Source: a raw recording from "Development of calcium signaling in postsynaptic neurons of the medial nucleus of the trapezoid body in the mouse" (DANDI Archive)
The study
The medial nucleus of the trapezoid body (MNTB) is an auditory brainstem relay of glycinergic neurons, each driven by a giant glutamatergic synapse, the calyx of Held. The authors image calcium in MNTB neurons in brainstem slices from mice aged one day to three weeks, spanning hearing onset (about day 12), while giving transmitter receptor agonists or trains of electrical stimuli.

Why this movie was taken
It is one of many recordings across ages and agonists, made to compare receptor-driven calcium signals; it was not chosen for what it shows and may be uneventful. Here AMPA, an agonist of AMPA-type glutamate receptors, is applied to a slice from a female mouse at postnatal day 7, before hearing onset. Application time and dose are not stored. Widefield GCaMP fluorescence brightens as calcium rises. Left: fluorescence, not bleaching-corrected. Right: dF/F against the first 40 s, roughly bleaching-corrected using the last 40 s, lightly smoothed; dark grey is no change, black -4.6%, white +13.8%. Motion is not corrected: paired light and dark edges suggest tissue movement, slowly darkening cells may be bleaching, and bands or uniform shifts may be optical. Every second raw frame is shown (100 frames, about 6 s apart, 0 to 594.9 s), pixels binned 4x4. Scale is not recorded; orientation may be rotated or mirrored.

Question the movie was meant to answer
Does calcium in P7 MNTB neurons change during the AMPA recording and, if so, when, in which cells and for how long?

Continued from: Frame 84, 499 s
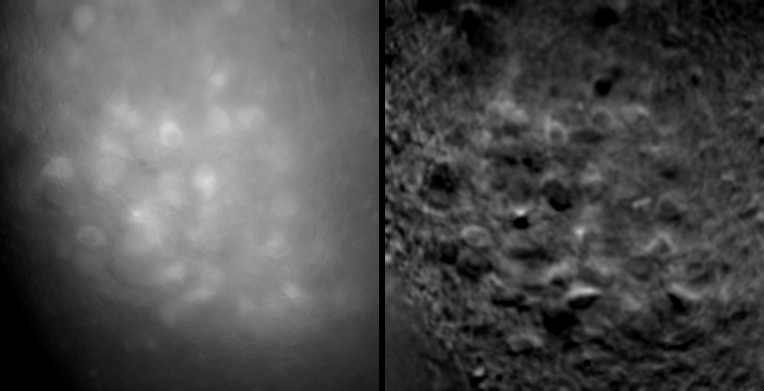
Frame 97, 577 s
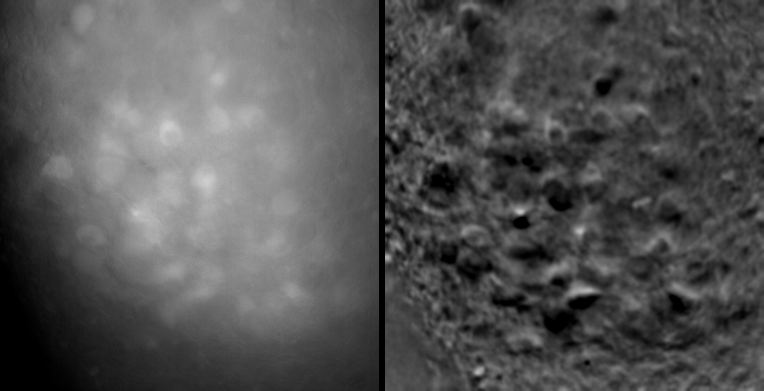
The MNTB neurons stay quiet through 577 s: no soma newly takes up calcium, and the last elevations fade slowly. The lower-edge soma, the adjacent pair and the left-flank soma's rim each lose a little contrast against their surroundings, as expected if pumps and exchangers are finishing clearance after entry through AMPA receptors or voltage-gated channels has waned. MNTB somata are known to carry the plasma-membrane calcium pump PMCA2 [PMC5304411]. The mid-cluster spot and the blurred patch above it decline too, but only slightly.

The spot rose sharply from a flat baseline near 216 s, so it probably began as calcium. Whether what remains after six minutes is still calcium or a lasting focus change is open, since the slice keeps creeping and the paired edges on the flattened cell inside the cluster grow with it. The bleaching correction is anchored to the last 40 s, so a shared return toward baseline is partly built in and cannot prove full recovery.

The outer field brightens by 511 s, darkens at 523 s and recovers by 541 s, with cell contrasts preserved, again probably optical.

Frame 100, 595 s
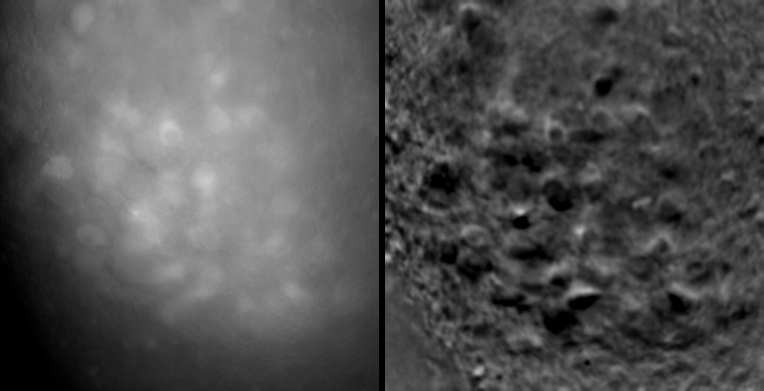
The MNTB neurons end the recording quiet: no soma takes up calcium between 577 and 595 s, and the remnants in the adjacent pair, the left-flank rim and the middle of the cluster do not measurably change. Somata, neuropil and dark cells dim together by 589 s, most toward the top and bottom of the field, and recover by 595 s, so this is optical rather than calcium clearance.

Across the movie, the slice responded at two levels. A broad rise began at about 150 s at one margin, spread over the field and crested near 190-220 s, probably from neuropil, out-of-focus cells and somata together. On top of it about a dozen cells rose individually, starting one by one from 150 to about 410 s, most staying above half their peak for two to four minutes, as expected if lasting depolarization kept calcium entry ahead of extrusion. Most other principal neurons did not exceed the surrounding glow, so their own calcium is unknown. Without an application record AMPA is the probable cause, and full recovery is unproven: late fading of the field resembles bleaching, and these last frames anchor the bleaching correction.

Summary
MNTB principal neurons relay auditory signals: a calyx of Held excites each one, and they send glycinergic inhibition onward. Bath AMPA bypasses the calyx. By depolarizing neurons it should admit calcium through voltage-gated channels and any calcium-permeable AMPA receptors, while pumps, exchangers and stores oppose the rise.

Before 150 s the slice crept steadily and bleached. One diffuse soma flashed briefly at 54 s, probably spontaneously, and a few bright somata lightened slowly, probably through focus. At about 150 s fluorescence turned upward at the lower and right margins, spread across the field within some 30 s, and crested near 190-220 s about 6-10% above its level at 144 s. Individual cells rose above this glow: a flattened cell below the cluster, the cell that had flashed and a patch at the lower edge (150 s), a flattened cell inside the cluster (from 156 s), the upper-edge cell (180 s), the left-flank cell (186 s), two adjacent cells (198 and 234 s), a lower right cell (210 s), a mid-cluster spot (216 s), an upper right cell (270 s), a lower-edge cell (324 s) and a blurred mid-cluster patch (about 409 s). Earlier responders faded meanwhile, probably as clearance overtook waning entry.

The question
Partly answered. Calcium probably rose broadly from about 150 s, in neuropil and many cells whose signals cannot be separated in widefield, and distinctly in about a dozen cells, with onsets from 150 to about 409 s. Most distinct rises stayed above half their peak for roughly two to four minutes; the left-flank cell lasted nearly six, and small remnants persist at 595 s. Most other somata rose with the surrounding glow but not above it, so whether they responded is unknown.

AMPA is the likely cause. The application time is not stored, but four of five companion recordings examined, including NMDA in this mouse, also turn upward at about 145-170 s. One P7 AMPA recording hardly did, and there is no vehicle control. After the crest the field fades about as fast as it bleached before, and the correction is anchored to the end, so recovery of the broad response is unproven; the fading of single cells against their neighbours is firmer.

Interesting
1. Adjacent cells responded about 35 s apart, and single-cell onsets spanned more than four minutes, although the broad rise crossed the field in about 30 s. Drug arrival alone cannot set such delays. Neurons may differ in AMPA receptors, excitability or depth. I am confident of the stagger, not its cause. Repeated applications would show whether the order is fixed; blocking spikes, calcium channels or calcium-permeable AMPA receptors would separate the routes.

2. The flattened cell below the cluster brightened at 150 s, within one frame and level with the onset of the broad rise, about 30 s before the first strong rise in the cluster. It could be a different, more sensitive cell type or lie closer to the arriving drug. That it responded is fairly sure, its identity is not. Cell-type staining would help.

3. Several initially bright somata lose contrast from about 150 s onward without recovering, the slice shifts sideways at the same moment, and the image has lost about a fifth of its fine detail by the end. Depolarized tissue may have swollen, or focus or flow changed; selective bleaching may add. The changes are clear, their cause very uncertain. A vehicle recording with a volume marker and focal stacks would distinguish these.

